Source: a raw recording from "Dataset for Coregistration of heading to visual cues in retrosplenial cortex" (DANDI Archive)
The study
The authors image calcium activity in mouse retrosplenial cortex, in local neurons or incoming axons, to ask how this region relates the sense of heading to visual landmarks. An awake, head-fixed mouse walks with the floor of an air-floated circular chamber turned by a motor, so its heading relative to the wall cues changes while its head stays still.

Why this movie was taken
It is one of many recordings, not chosen for what it shows. Male mouse SKKS095 (Slc17a7-Cre) has virally delivered GCaMP in axons and boutons from the anterodorsal thalamic nucleus (6s in the file, 7b in the paper); they brighten when active. Identical cues are on opposite walls; lighting is not recorded. Single two-photon panel, 1.82 µm per pixel, about 690 µm across; no scale bar or clock. The 180 frames cover 0 to 53.7 s, 0.3 s apart, each averaging three raw frames (10 frames/s assumed; the file also says about 20). Chamber still until 3.8 s, then turning at about 20 degrees/s; full turns completed at 22.5 and 40.4 s. Starting heading about -4 degrees. Pixels binned 2x2, lightly smoothed, fixed contrast; motion and bleaching uncorrected. Excerpt of a longer recording.

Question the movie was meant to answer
Does axon fluorescence change with chamber movement or heading and, if so, where and when?

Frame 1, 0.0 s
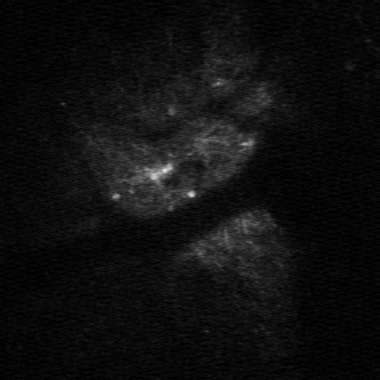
The tissue is the axonal arbor that anterodorsal thalamic neurons send into retrosplenial cortex, probably in its superficial layers, where other work finds these afferents dense. Many anterodorsal neurons are head-direction cells: each fires most around one preferred heading, and vestibular and self-motion signals, anchored by landmarks, keep that preference aligned. Spikes travelling into the boutons open calcium channels, triggering glutamate release onto retrosplenial neurons, and GCaMP reports the same calcium rise, smeared over roughly a second or more by its slow decay. Here the floor will turn while the head stays fixed, so vestibular input is largely missing, and visual cues and walking must move the heading signal. Because the opposite walls match, a purely visual response could recur every 180 degrees, whereas a true heading signal should recur once per turn.

With the chamber still near -4 degrees, labelled neuropil forms a diffuse, finely textured mesh on both sides of a broad dark band, probably a blood vessel and its shadow. A streak about 45 µm long stands out, probably bundled or clustered axons. The compact round spots, around 10 µm across, are too large for single boutons and may be swellings or autofluorescence. One frame cannot separate activity from dense labelling, so this is only the baseline.

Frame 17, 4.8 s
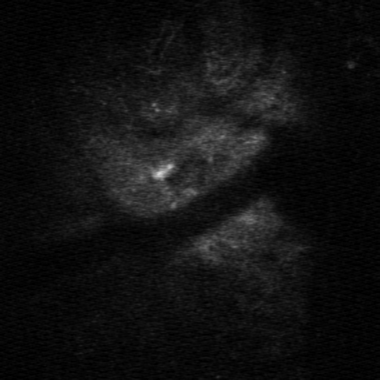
While the heading held still, the thalamic axons probably settled to lower calcium. The mesh on both sides of the dark band dims by about 14% over four seconds. The streak and the fine strands near it and on the far bank fade with it, as if a burst from before the clip were clearing, and a small spot near the lower left edge of the mesh has dimmed by about 1.5 s. Slow focus drift or bleaching could contribute. The round spot beside the band stays bright through 3.9 s.

By 4.8 s, about a second into the turn, the mesh has jumped by about 27% within 0.6 s, and the brain has moved by roughly 7 µm, as the mouse braces or steps. The round spot all but disappears, while new fibres and a pair of puncta appear elsewhere and the borders of the dark band change shape. Calcium cannot reshape a vessel's shadow, so axons from a neighbouring depth have likely entered the plane. Here the brightening cannot be cleanly separated from that shift. However, in two other axon recordings of this dataset the mesh brightens by 14-26% at the same moment with little sideways movement, so movement- or turn-driven firing probably contributes. Heading has changed by only about 20 degrees, too little to test tuning.

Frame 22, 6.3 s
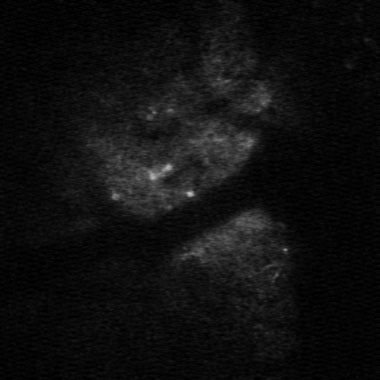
The brain is probably slipping back toward its resting depth, which accounts for much of the structural change, while the thalamic mesh stays brighter than before the turn. The round spot beside the dark band returns faintly at 5.4 s and is compact and bright by 6.0 s. Over the same second a spot regains brightness at the lower left edge of the mesh, the fibres above the mesh fade, the streak resolves into two lobes joined by a thin bridge, and the far bank of the band changes outline. Axons do not remodel in a second, and calcium cannot move a vessel's edge. The return is uneven, with a partial reversal near 5.7 s, as stepping or bracing might cause.

By 6.3 s the round spot is as bright as it was just before the turn, yet the mesh is still about 18% brighter near it and about 30% brighter on the far bank. A rise in axonal calcium with movement or turning would do this, though the depth match is not exact.

If the lower left spot is the one that dimmed by 1.5 s, that earlier loss may also have been motion rather than calcium decay. The puncta and short fibres now visible in the far-side mesh could include active boutons, but they appear during the same shift. Heading has moved only about 50 degrees, so tuning remains untested.

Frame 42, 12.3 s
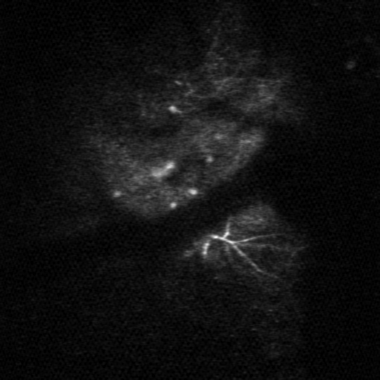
Two neurons have probably fired within two seconds of each other, one on each side of the band. By 10.5 s a branched process lights up above the main mesh, with a bright spot at one end, just after a small shift of the brain that was already reversing; it has faded by about 11.7 s. On the far side, a stalk and several branches brighten at 11.7-12.0 s while the round spot and vessel border hold nearly still, and by 12.3 s a tree about 150 µm across shines there. Its branches brighten within about 0.6 s of each other, as when spikes or a regenerative calcium event spread through one cell. The brain shifts clearly only at 12.3 s, after the onset, so calcium is the likelier cause, although the shift probably brings more branches into view.

The thick, smooth branches tapering from a common stem resemble a pyramidal cell's apical tuft more than a beaded thalamic axon. Retrosplenial cells that project to the anterodorsal nucleus lie mainly in deep layer 6 (PMC10932540) and might have taken up virus there; some viruses of this type can instead cross into postsynaptic cells (PMC10504749). Either route is a guess.

The mesh is still about 10-15% above its late still-chamber level at 8-9 s, when the brain sits close to its earlier position, so part of that rise is probably calcium. Single fibres flash at 7.2 and 11.4 s. The floor has turned roughly 160 degrees. Heading tuning predicts the near tree's return near 28.4 s and the far tree's near 30 s; a purely visual response also predicts them near 19.5 and 21 s.

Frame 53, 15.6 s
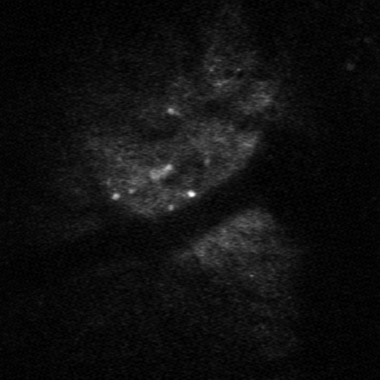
The far-side neuron that fired near 12 s has stopped, and its calcium is clearing. Its outer branches fall within about a second and its thicker core fades over about 3 s, leaving only diffuse mesh by 15.6 s. Slow GCaMP decay after a brief burst, helped at first by the brain's return, would give this. The tissue at 14.4 s sits much as it did at 12.3 s, with the same streak shape and spots, yet the tree is far dimmer. That strengthens the case for calcium over a depth excursion.

The near-side neuron fires again: the process that lit up at 10.5 s is bright by 12.6-12.9 s, now as a fuller tree nearly 200 µm across, and is almost gone by 14.4 s. The two trees lie almost 300 µm apart, so they are probably two neurons. Their bursts overlap, but the near one had already fired earlier on its own, so a shared drive such as movement or arousal would have to act unevenly on them. A small depth shift may have helped reveal the near tree's second, fuller appearance. Two bursts separated by about 40-50 degrees of turning suggest that any heading preference in this cell is broad.

Most of the mesh changes little while the floor turns another 60 degrees or so. The round spot's recovery probably reflects the brain settling back.

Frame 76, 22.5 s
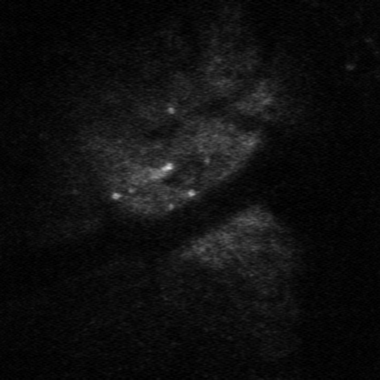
Part of the near-side neuron has probably fired again and gone quiet, while the far-side tree stays silent. By 16.8 s a thin process, traceable in pieces for almost 200 µm, shines above the main mesh, its short branches meeting a spot. It follows the rising branch and the tailed spot seen with the near tree at 10.5 and 12.9 s, so it is probably the same cell, with the central junction now dim; an overlapping axon or dendrite remains possible. It is gone by 18.0 s. Neighbouring spots and the vessel border barely change at its onset, so calcium is likelier than a depth shift.

Neither full tree reappears between 19.5 and 22.5 s, about half a turn after each lit up. This weakens the purely visual explanation, since matching walls should have evoked a response again, but one missed repeat could also reflect unreliable firing.

The round spot beside the band dims gradually after 19.2 s while the streak's upper end brightens and its lower lobe blurs, probably slow depth drift, with local activity possible. The mesh also sinks slowly, nearly reaching its late still-chamber level by 21.3 s although the floor is still turning, so turning alone does not hold it up. The first full turn ends with no mesh-wide surge, so any heading signal is sparse or mixed across axons with different preferences.

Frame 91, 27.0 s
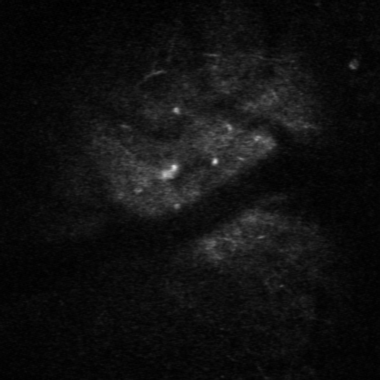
Several thin fibres have probably fired together, just before the brain shifted again. After a brief sideways slip near 23 s and about two seconds of near stillness, one faint process appears beyond the lower left of the mesh around 24 s, then a short streak on the far side of the band, brightest near 24.9 s. By 26.1 s fine segments shine above the main mesh and along its tapering end, spread over roughly 250 µm. The spots, streak and vessel border have barely moved, so calcium is likelier than a depth change. The segments could be branches of one axon, or several axons sharing input; thin dendrites remain possible.

By 27.0 s the plane has clearly changed: the round spot beside the band vanishes, its neighbour brightens and the far mesh changes outline. The fibres' dimming therefore cannot be read as calcium decay alone. Firing just before displacement suggests movement or arousal, but heading, about 70 degrees when they lit up, could also contribute. Tuning would predict these fibres again near 44 s.

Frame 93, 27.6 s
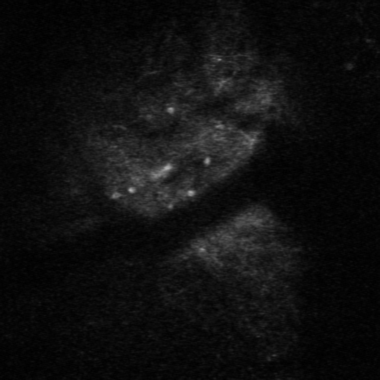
The brain is probably sliding back toward its earlier depth, carrying the thalamic axons with it, so this interval says little about firing. The compact spots move together by roughly 10 to 14 µm in the same direction. The round spot beside the band returns as a smudge at 27.3 s and is compact by 27.6 s, while its neighbour dims. Two spots at the lower left edge of the mesh sharpen, and the streak's two thick lobes thin into one slanting bar. The far mesh also gains a sharper edge, so the change includes depth as well as sideways slip, as stepping or bracing might cause.

The fibre above the mesh fades within 0.6 s, and the short far-side streak is gone by 27.3 s. That is fast for GCaMP's slow decay, so they more likely left the plane than simply fell silent. Heading has advanced only about 10 degrees, and neither tree has reappeared.

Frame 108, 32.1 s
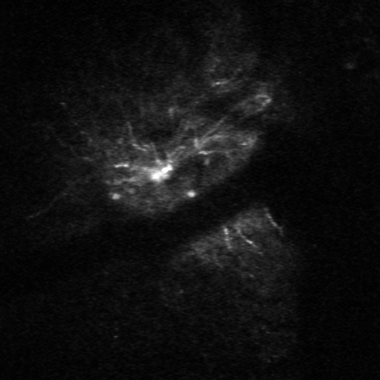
The near-side neuron has fired again one turn after its first burst, and a second neuron then fires strongly through its whole branched process. Between 27.9 and 29.1 s the near tree returns above the mesh with the same junction, arms and tailed spot as at 12.9 s. The round spot's dimming at 28.2 s means a depth shift helps at first, but the tree is still bright at 28.8 s when the brain is back in place. Its first burst came near a heading of 122 degrees and this one spans about 105-125 degrees, as heading tuning predicts. It also fired near 165 degrees and partly near -115 degrees in the first turn without a matching repeat here, so one return is suggestive, not proof. The far-side tree is absent at 30.0 and 30.6 s, when strict tuning predicted it.

From 31.5 s the streak flares, and by 32.1 s branches radiate from it across the mesh, the longest faint one reaching about 250 µm. The round spot stays put and the band's border barely changes, so calcium is likelier than depth shift. Branches converging on the streak suggest it is a dendritic trunk or branch point, perhaps of a pyramidal cell, rather than the bundled axons I first proposed. Three thin processes on the far bank light up in the same 0.3 s step at 31.8 s. They could be branches of this cell passing beneath the vessel, or other cells sharing its input, movement or arousal.

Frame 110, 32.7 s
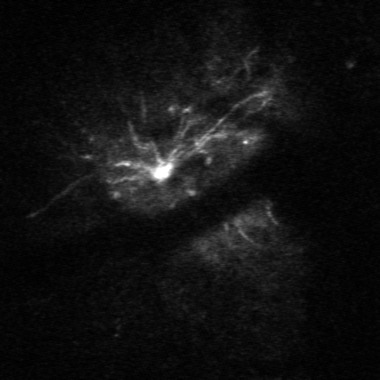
The neuron's calcium keeps rising, and its branches now read as one tree. By 32.4 s the streak has brightened and thickened while the round spot and far bank hold almost still, so this first step is probably continued firing or a dendritic calcium event. By 32.7 s the streak's lobes have fused into a glowing hub about 35 µm across, with smooth branches meeting it from several sides, one running more than 200 µm along the band. That strengthens the case for a dendritic trunk or branch point over bundled axons; a cell body is less likely at that width, though glare from saturation may enlarge it.

The second step is mixed with movement. The round spot dims and smears, two spots sharpen above the mesh, and the far-bank fibres weaken together, faster than slow GCaMP decay would readily explain. Branches may therefore look sharper partly because they entered the plane. Heading advances only about 10 degrees, so tuning gains no new support.

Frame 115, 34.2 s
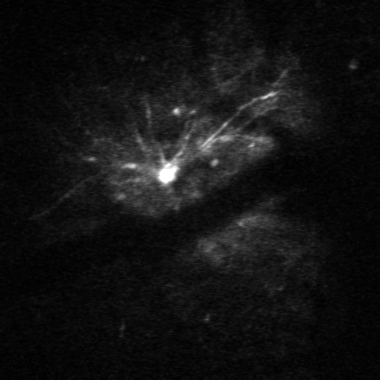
The neuron whose trunk or branch point forms the hub is still loaded with calcium, from continued firing or slow GCaMP decay. The hub stays saturated throughout, although the brain settles back and then slips away again. By 33.6 s the round spot beside the band is compact and its neighbour faint, so the plane is near its depth before the 32.7 s shift. At that depth the hub now glows as a rounded mass instead of a two-lobed streak, which favours a real calcium rise. A trunk seen end-on would fit; glare still leaves a cell body possible. From 33.9 s the brain slides some 10 µm sideways into a fresh excursion, and by 34.2 s the round spot is almost lost and its neighbour is sharp.

The branches are less trustworthy: the long one along the band blurs and breaks at 33.9 s, then sharpens within 0.3 s as the plane moves, too abruptly for calcium alone. A thin, beaded process beyond the mesh shows at 33.0-33.6 s and is gone by 34.2 s; it could be a thalamic axon. Far-bank fibres also vanish, probably largely through motion. Tuning predicts this neuron's return near 49-50 s; a visual response, also near 40-41 s.

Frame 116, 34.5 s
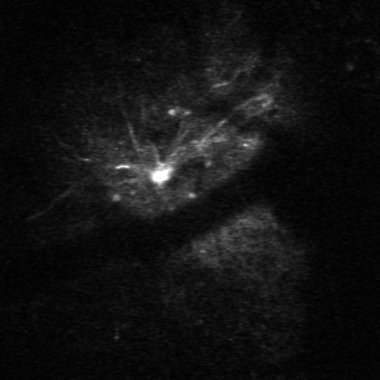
The brain has probably jolted back toward its resting position, swinging the thalamic axons and the active neuron through the plane again, so this 0.3 s says little about new firing. The hub slips about 14 µm sideways, the round spot beside the band reappears, its neighbour dims and the far mesh regains a sharp edge, as at the end of earlier excursions. The long branch breaks into a short segment and a looped patch, far too fast for GCaMP decay. A short fibre appearing above the mesh could be active, but its timing favours motion.

The hub stays saturated both in the excursion and after it, so its calcium is probably still high, and the bright structure must extend some distance in depth, as a steep trunk or a cell body would. The long branch's link to it is less certain than I implied: at 34.2 s its bright part stopped some 80 µm short, though a diffuse strand now partly bridges that gap. Heading has moved only about 6 degrees, leaving tuning untested.

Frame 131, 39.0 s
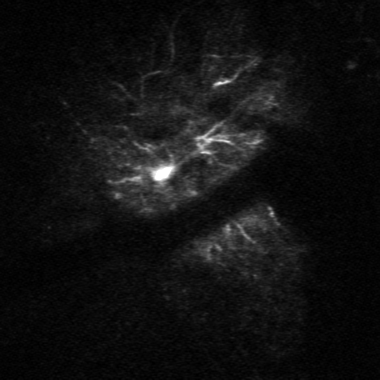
Several sets of processes have probably fired in sequence after the hub's big burst. The three fine fibres on the far bank, the ones that lit up with the hub at 31.8 s, return by 35.4 s and peak near 35.7 s. The brain has settled back by then, so renewed calcium probably adds to the effect of position. They fade by 37.5 s with the branches near the hub.

Between 37.2 and 38.1 s the fibres above the mesh light up in the same layout as at 26.1 s: a straight line, a curved segment, two thin risers and two short streaks. The same set has therefore fired at two headings about 130 degrees apart, which argues against narrow tuning in it. From 38.1 s a branched cluster, or fork, about 90 µm from the hub brightens, and by 38.4-38.7 s the far-bank fibres and a different group of fibres above the mesh join it. The spots change only modestly at this step, so calcium is the likelier cause, although the round spot's dimming and a sideways slip at 39.0 s add displacement. A thin process seems to link hub and cluster, but overlap of two cells is possible, because the cluster stayed dark when the hub first fired at 31.8-32.4 s.

The hub stays saturated, so decay or refiring is hidden. The far-bank fibres' return after only about 60 degrees, and no comparable burst one turn earlier near 20.5 s, favour shared input or arousal over narrow heading tuning.

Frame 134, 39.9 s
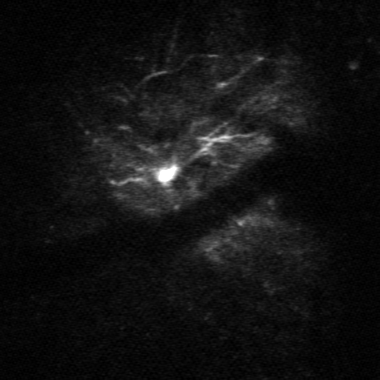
The brain is probably sliding to another depth, carrying the active neurons through the plane, so most of this change is not new firing. The round spot beside the band dims and is lost by 39.9 s while its neighbour sharpens, and the hub slips about 8 µm sideways, as in earlier excursions but spread over nearly a second. The far-bank fibres shrink to a faint spot by 39.9 s, faster than slow GCaMP decay would readily explain. Above the mesh one fibre dims while an arching process comes into view over about 150 µm, probably as different segments enter the plane.

The branched cluster stays bright but shows different branches, and by 39.9 s a thicker stalk runs from it almost to the hub. That strengthens the case for one neuron whose dendrite meets the hub, which could be a trunk or a cell body.

The hub remains saturated, so a visually driven response expected near 40–41 s could be hidden.

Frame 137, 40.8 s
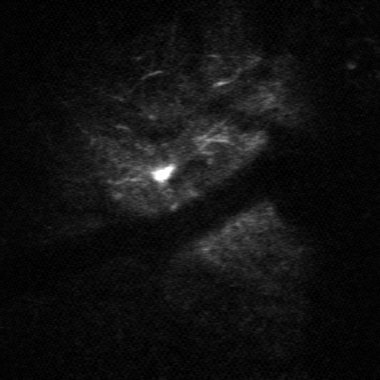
The brain is still rocking between depths, which probably explains most of the change in the active neuron's branches. At 40.2 s the stalk runs unbroken for about 100 µm from a corner of the hub to the branched cluster, the clearest link yet between them. It does not settle whether they are one neuron: the cluster was dark when the hub first fired, and two processes overlapping in a displaced plane could look like this. By 40.5 s most of the stalk is lost, and by 40.8 s only faint crossing branches remain. That is too fast for slow GCaMP decay, and the hub slides roughly 10 µm back as the far mesh regains its sharp edge.

The hub stays saturated but narrows from a rounded mass to a wedge with a drawn-out corner where the stalk left. A trunk branching, or a cell body giving off dendrites, would look like this; falling calcium may contribute.

The second full turn, completed at 40.4 s, again brings no mesh-wide surge. No new brightening marks the predicted visual response, but saturation and motion could hide one in this neuron.

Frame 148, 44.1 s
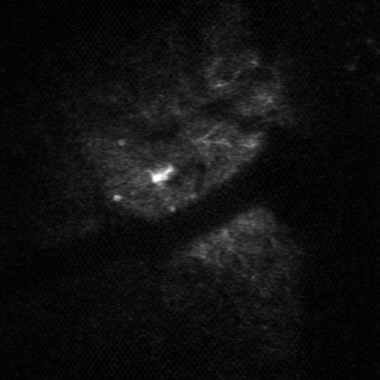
The active neuron is probably falling quiet and clearing its calcium. From 42.6 s the spots along the mesh edge and the vessel border hold nearly still, yet the forked branches of the cluster dim steadily to faint threads by 44.1 s, a pace that suits slow GCaMP decay. Much of the hub drops out of saturation over the same period, exposing two unequal lobes with a thin process leaving one corner. It is about 45 µm long, like the original streak, and this outline suits a branching dendritic trunk better than the rounded cell body that glare had allowed. Fading together weakly supports one neuron for hub and cluster.

The fork's peak at 42.0 s is harder to read. Thin fibres flash above the mesh and near its tapering end, but edge spots appear in the same step, so depth shift mixes with possible firing. The fibres seen at 26.4 s have not rebrightened by 44.1 s, about one turn later, which gives no support for heading tuning.

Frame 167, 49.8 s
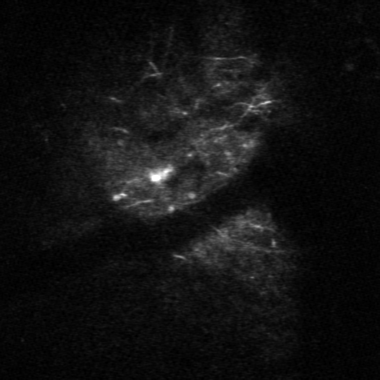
Several neurons or axons have probably fired in sequence, cleared their calcium, and given way to a different set. With the edge spots and vessel border nearly still, the fork rebrightens at 44.4 s and holds while the hub goes on dimming. From 45.3 s the hub swells and the same three far-bank fibres light up in step with it, as they did at 31.8 s, so they are probably branches of that cell or tightly coupled to it. One is beaded, as a thalamic axon would be. All fade over about 3 s, as slow GCaMP decay would give. A stalk again links fork and hub at 46.8 s, but the fork led the hub by about a second and had stayed dark in the hub's first burst. In visual cortex, branch-specific events are rare within one tuft (PMC6974354), so two overlapping cells are the likelier reading; a local dendritic event remains possible.

At 49.5 s many other thin processes light up above the mesh, along its lower edge and on the far bank. The upper ones repeat the set seen at 26.1 and 37.5 s, now at a third, widely separated heading. The mesh on both banks brightens by about 10% in the same step. The brain has not moved sideways, so firing is likely, though an enlarged edge spot suggests some depth change.

The hub rebrightens from 45.3 s, about 75 degrees of turning before the return that tuning predicted, and changes only slightly at 49-50 s. This weakens heading tuning for that neuron, although saturation hides part of its signal. The near tree does not reappear near 46 s, its next predicted time, but the plane has drifted since, so its absence is inconclusive.

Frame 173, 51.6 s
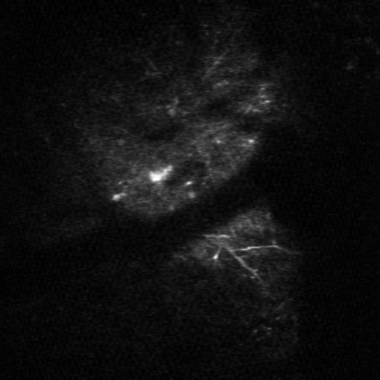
A neuron on the far bank has probably fired throughout its branched process, as a brief brightening of the whole mesh ends. Its tree is absent at 50.4 s, faint at 50.7 s and bright by 51.0 s, with smooth branches spanning roughly 175 µm around a common junction. The spots along the band barely change at onset, so calcium is likelier than depth shift. A sharp neighbour beside the round spot by 51.0 s and fading edge spots suggest that drift then contributes. The tree lies on the same bank as the one at 12.3 s and has a similar size and junction, but its branches do not overlay the earlier ones even after allowing for displacement. It is more likely a different neuron, or the same one cut at another depth.

If it were the same cell, it fired about 60 degrees later in the turn than before, after skipping the middle turn. So this is not a clean repeat at one heading, and arousal or movement fits as well.

The mesh peaks at 50.4-50.7 s, about 20% above its level at 48.9 s on the near side and nearly 30% on the far side, with under 2 µm of sideways movement. It has sunk back by 51.6 s together with the fibres above and within it. That looks like a burst of population activity clearing, mixed with some depth drift. The hub loses some saturation, so that neuron is probably still clearing calcium.

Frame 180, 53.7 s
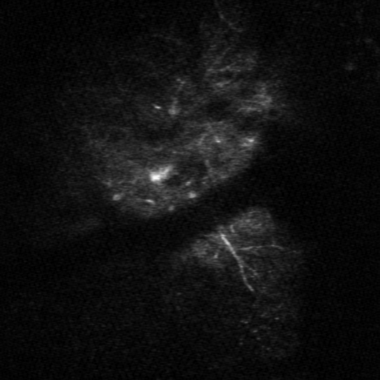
A second far-bank process has probably become active while the tree that lit up at 51.0 s clears its calcium. The tree holds through 52.2 s, then dims. By 52.8 s a straighter, thicker process about 115 µm long crosses or joins its branches, so it could be another dendrite of that neuron or a neighbouring cell. The round spot and vessel border stay nearly still, favouring calcium, but the tree's branch nearest the band fades too fast for slow GCaMP decay alone and an edge spot changes shape, so a small depth shift contributes. A short curved fibre appears in the main mesh at the same step, and thin fibres follow above it by 53.4 s. The hub keeps fading, as its calcium probably clears.

Over nearly three turns, bursts are mostly staggered. One near-side tree returned close to its first heading after one turn, but it also fired at other headings and was not seen in the third turn. The fibres above the mesh and the far-bank trio lit up at widely separated headings. That leaves thalamic head-direction tuning unresolved, since the brightest signals look dendritic and motion is uncorrected.

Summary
Anterodorsal thalamic axons carry heading signals into retrosplenial cortex in other work, and GCaMP reports their calcium as spikes arrive. Here the diffuse mesh, probably mostly those axons, dimmed by about 14% while the chamber was still (0–3.8 s), jumped by about 27% as the turn began, and stayed some 10–15% raised at 8–9 s. It had nearly sunk back by 21.3 s, and brightened again by 20–30% around 50.5 s.

Branched processes flared against it. A near-side tree fired at 10.5 and 12.6–13.2 s, partly at 16.8 s, and again at 27.9–29.1 s; a far-side tree fired once, at 11.7–12.3 s. From 31.5 s another neuron fired strongly: its hub saturated by 32.4 s, with smooth branches radiating from it, stayed bright beyond 40.8 s, dimmed after 42.6 s, rebrightened from 45.3 s, and was fading at 53.7 s. Three far-bank fibres lit up with it at 31.8 and 45.3 s, and also near 35.7 and 38.4 s. One set of thin fibres flashed at 26.1, 37.5 and 49.5 s, and far-bank processes lit up from 50.7 s. The brain repeatedly slipped, notably near 4.8, 12.3, 27.0, 32.7, 34.2 and 39.9 s, so some apparent changes are displacement.

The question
The movie answers this partly for whether, when and where fluorescence changes, and not for heading tuning. The mesh rose with turning onset. The brain moved by about 7 µm at that moment, but the rise outlasted the movement, and two other axon recordings of this dataset brightened by 14–26% with little sideways movement. A movement- or turn-related calcium rise is therefore probable, though not separable from running or arousal. It did not last as long as the turning.

Calcium probably rose in individual processes at 10.5–12.3, 26.1, 31.5–32.4, 38.4, 44.4–45.3 and 50.7–51.0 s, when nearby landmarks were nearly still. The near tree's return at 27.9–29.1 s, at about 105–130 degrees against 122 degrees one turn earlier, is the one repeat that fits heading tuning. However, that cell also fired near 165 and -115 degrees and was not seen near 46 s. Neither early tree recurred half a turn later, which speaks against a purely visual response. The far-side tree was missing at 30.0–30.6 s, and the tree at 51.0 s does not match its branches. The hub rebrightened about 75 degrees too early, and the fibre set of 26.1 s lit up at three headings at least 100 degrees apart. The brightest signals look dendritic, saturation hides the hub, and under three turns cannot establish or exclude axonal tuning.

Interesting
1. Smooth branches converge on a thick hub (32.7 s), suggesting that local neurons express GCaMP. Other axon recordings of this dataset also show thick branched processes, so this may be common to the preparation. The route could be uptake by deep-layer retrosplenial axons in thalamus (PMC10932540), spread into postsynaptic cells (PMC10504749), or stray virus. I am moderately confident that they are dendrites, but unsure of the route. A depth stack, cell-filling and histology of the injection site would test this.

2. The hub's calcium stayed high for over 10 s (31.8 to beyond 42 s), far longer than the roughly 3 s clearing of the far-side tree. Repeated firing, dendritic plateaus or poor calcium handling in a stressed cell could explain it. The persistence is fairly secure, the cause a guess. Unsaturated, faster imaging with electrical recording, and later checks of the cell's health, could separate these.

3. The fork brightened at 44.4 s, about a second before the hub, and stayed dark when the hub first fired at 31.8–32.4 s. Branch-specific events are rare in the tufts of visual cortex neurons (PMC6974354), so two overlapping cells seem likelier than a local dendritic event. My confidence is moderate, because changing depth can hide a branch. Fast volumetric imaging while tracing their connection would decide.

